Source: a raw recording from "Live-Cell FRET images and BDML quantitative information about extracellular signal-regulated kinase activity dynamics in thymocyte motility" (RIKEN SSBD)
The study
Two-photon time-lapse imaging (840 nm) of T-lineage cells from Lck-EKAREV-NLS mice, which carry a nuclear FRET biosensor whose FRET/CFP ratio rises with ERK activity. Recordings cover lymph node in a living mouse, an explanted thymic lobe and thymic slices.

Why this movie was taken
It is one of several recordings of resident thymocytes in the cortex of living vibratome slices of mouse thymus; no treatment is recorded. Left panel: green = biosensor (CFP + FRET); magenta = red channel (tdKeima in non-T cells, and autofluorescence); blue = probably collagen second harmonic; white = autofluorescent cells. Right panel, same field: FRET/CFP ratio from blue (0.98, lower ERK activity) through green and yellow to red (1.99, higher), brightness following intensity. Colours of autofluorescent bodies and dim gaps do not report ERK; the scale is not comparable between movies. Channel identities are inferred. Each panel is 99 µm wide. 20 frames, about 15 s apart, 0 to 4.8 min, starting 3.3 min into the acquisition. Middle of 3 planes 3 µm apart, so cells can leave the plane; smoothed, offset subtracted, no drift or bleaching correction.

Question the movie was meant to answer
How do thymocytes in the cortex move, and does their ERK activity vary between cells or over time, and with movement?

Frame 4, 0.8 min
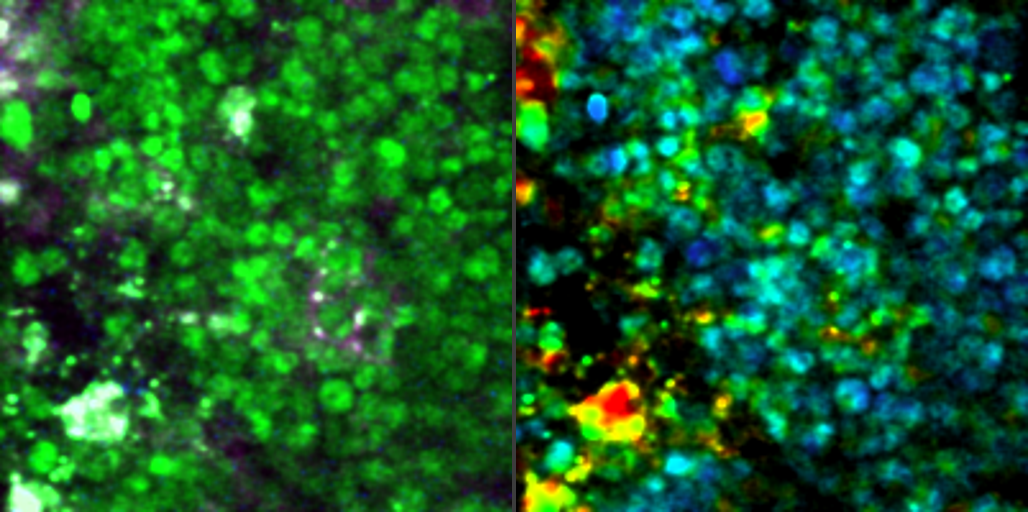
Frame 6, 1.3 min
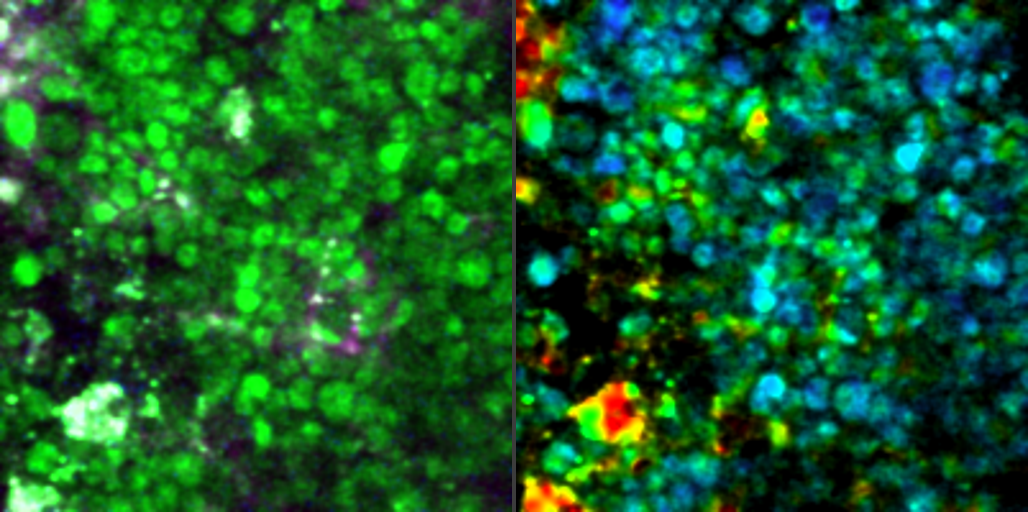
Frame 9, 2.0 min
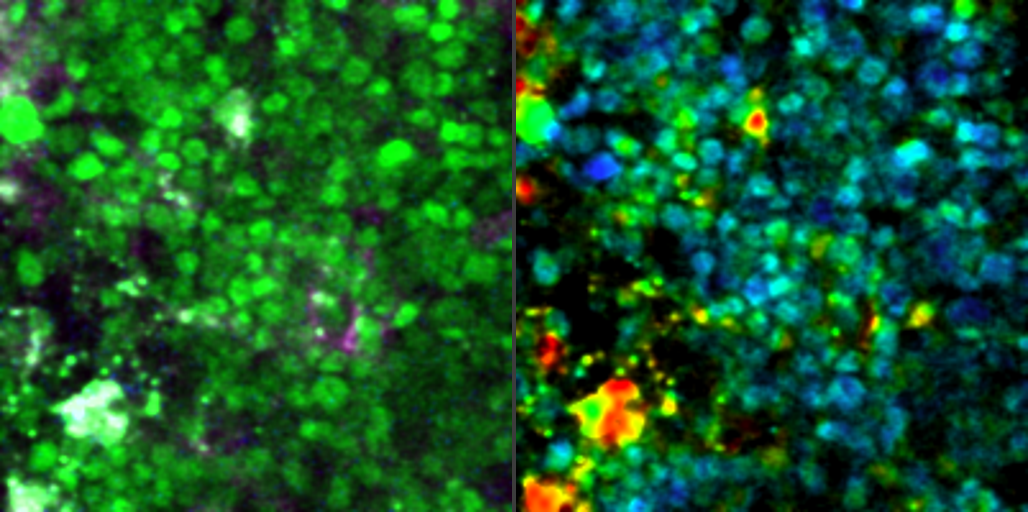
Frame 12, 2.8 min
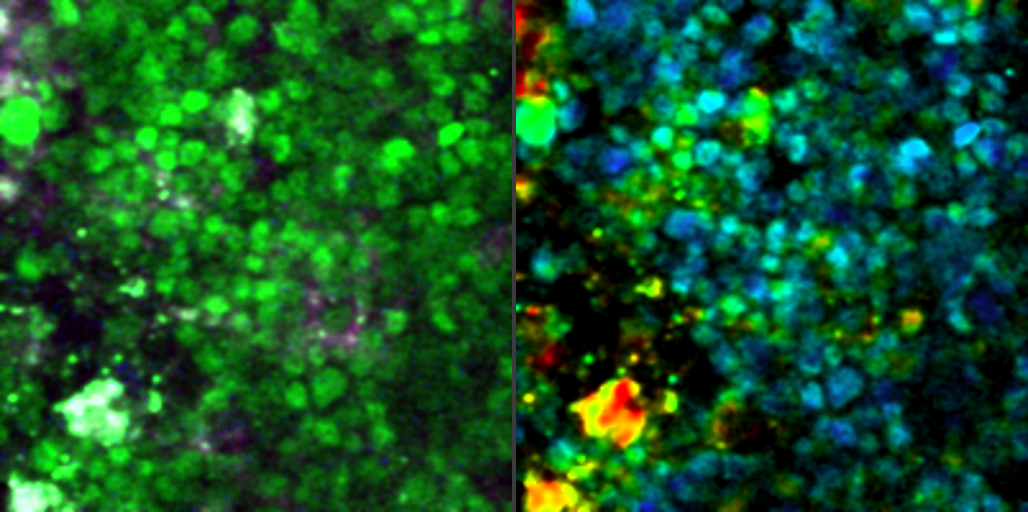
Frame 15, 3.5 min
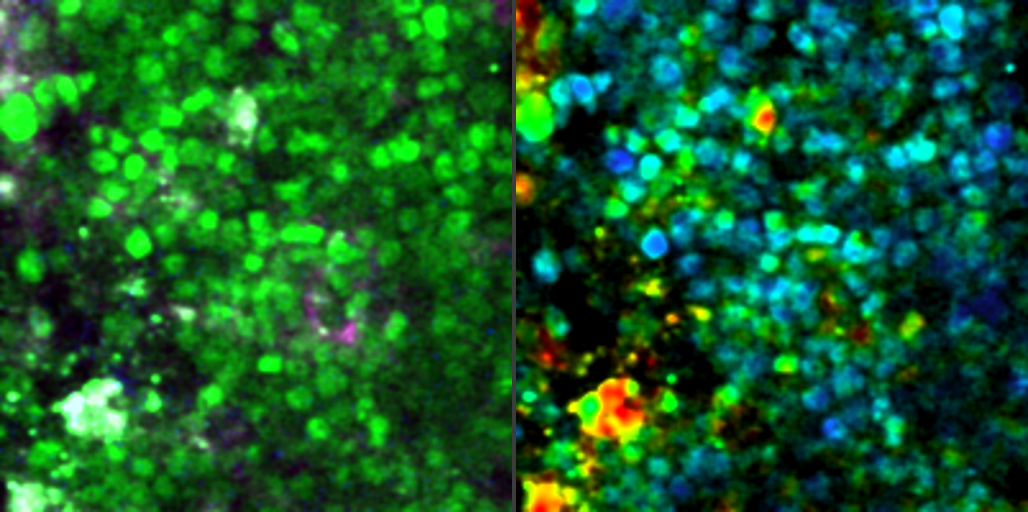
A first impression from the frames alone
One almost stationary thymocyte goes from low to high ERK over about two minutes beside a red-channel cell. Seen: according to the notes, this nucleus climbs from about 1.15 to about 1.45 by 0.8 min and about 1.7 by 2.0 min, shifting little, then declines slightly and fades, while an adjacent nucleus stays very low. This is the largest sustained ratio change among the nuclei that could be followed. Established: TCR engagement can activate ERK through Ras, Raf and MEK, and selecting TCR signals in slices can come with a migratory pause. Inference: this may be the onset of such a signal at a stromal contact. The stepwise climb with a still nucleus fits sustained activation better than a flicker. Autofluorescence next to it grows after 2.5 min, and a cell swap around 1.3 min is possible.

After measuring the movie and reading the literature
One slow thymocyte's ERK signal climbs within minutes
In a living slice of mouse thymus, one slow-moving spot that looks like a single immature T cell went from among the lowest to among the highest ERK readings within about two minutes, the only one of 112 followed chains of nuclei to do so, but a second cell slipping into its place cannot be ruled out from one optical plane.

The test that would decide this, following the nucleus in the planes above and below, cannot be run on these files. What can be said is that the ratio at one site rose and stayed high, in 1 nucleus of this movie.

Most cortical thymocytes here hold their ERK reading over five minutes. One nucleus at the right goes from 1.13 to 1.45 by frame 4, 1.50 by frame 8 and 1.7 by frames 9-10, and stays about 1.5-1.7 until frame 19. The first reader's values are right. The field median is flat. Of 112 chains of nuclei linked by overlap, 14 of them starting low, this is the only one to rise by 0.4 or more; of 40 non-overlapping tracks linked by position it is again the only one.

Is it one cell? From frame 2 to 9 consecutive outlines overlap by 0.64-0.80, and 423 sampled frame pairs overlapping that well differ by at most 0.24 in ratio. Rebuilt CFP falls and FRET rises between equally bright frames 2 and 10. Against this, overlap is only 0.35 at frames 1-2 and 0.32 at frames 9-10, and a stricter linker loses the nucleus. It dims at frames 5-6 and climbs in two steps. A neighbour also rises by 0.17 and the surroundings by 0.07 in frames 1-4, so part of the first step may be shared. Background-subtracted CFP and FRET both fall in frames 2-4. I put a single-cell rise at 50% and replacement in depth at 40%. Red signal is too small for autofluorescence to explain the main change.

In 1 of 3 other movies an isolated nucleus rises from 1.41 to 1.63 while its section shrinks and its light fades; it may be leaving the plane or unwell. Scaled to each movie's spread, the largest rises are similar in size.

The cause is untested. A faint red rim lies beside the nucleus from the start, and red just outside it rises slightly at frames 3-8, which is compatible with closer contact but also with drift of the rim or focus. The cell moved at 2.2 um/min before the peak and 2.9 um/min after it: it was slow while low and did not pause.

The nearest paper is the source, PMC6277225 (opened): heterogeneous cortical ERK, spontaneous pulses rarely observed, low-ERK cells fast. Its text and captions do not describe this switch; figures, videos and methods supplement were not available. Calcium signals of about four minutes in slices are known (PMC8116051). What remains new is a single example.

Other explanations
(1) Replacement or mixing along z by a high-ratio nucleus, about 40%. For: dim frames 5-6, two-step climb, broken strict chain, packed tissue. Against: overlap 0.64-0.80 from frame 2 to 9, CFP and FRET centroids within 0.41 px (this excludes side-by-side nuclei only, not stacked ones), high nuclei rare (99th percentile of bright non-red pixels 1.61). (2) Shared local change (out-of-focus light, smoothing, neighbour spill) feeding the first step, with only a smaller true rise: about 5%. For: lower-left nucleus +0.17 and surroundings +0.07 in frames 1-4. Against: surroundings return to 1.26-1.31 while the nucleus goes on to 1.7. (3) Autofluorescence, about 3%. Autofluorescent pixels have about 1.1 units of S per unit red; the red rise of about 10 units adds about 11 of 194-208. Red beside the nucleus does rise at frames 3-8, and it may distort the later ratio. (4) Noise or display, about 2%. (5) If real, the cause may be TCR-MHC, integrin or matrix, chemokine, or stress in a cut slice; nothing here separates these.

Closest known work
Nearest: PMC6277225 (opened), same dataset and sensor: heterogeneity, rare spontaneous pulses, high-ERK cells slow and low-ERK cells fast, ERK fluctuation in medullary CD4-SP cells that depends on MHC-II. Left as new: one resident cortical site followed from low to high in two minutes, slow while still low. PMC8116051 (opened): serial calcium signals of about 4 min with a pause in OT-1 thymocytes in slices, one every 75 min (OT-1) to 2 h (TG6), pause weak or absent for low self-reactivity; similar duration, but calcium, not ERK. PMC3660248 (opened): added negative-selecting peptide gives calcium rise and arrest within minutes in slices; evoked, calcium. PMC6525199 (search abstract only): two-photon of thymocytes meeting antigen-presenting cells; no ERK in the abstract.

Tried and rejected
Global drift or bleaching: field median flat. Autofluorescence: red too low for the main rise. Side-by-side nuclei: centroids coincide; stacked nuclei not testable. Two automatic linkers miss the event: the strict distance linker broke at frame 10 and the IoU>=0.5 linker loses it. The looser IoU>=0.3 and hop linkers find it first, which shows the measure can detect such a rise but also that the result depends on tolerant linking. The 0422 candidate is hopping. Could the excerpt or processing have made it? The record gives a single middle plane of three, not a projection, so a cell exchange in depth would look like this. The 1 um smoothing of the ratio spreads neighbours into the nucleus and could soften a sudden exchange in space, though no averaging over time is stated. The fixed colour scale and flat field median argue against a display effect.

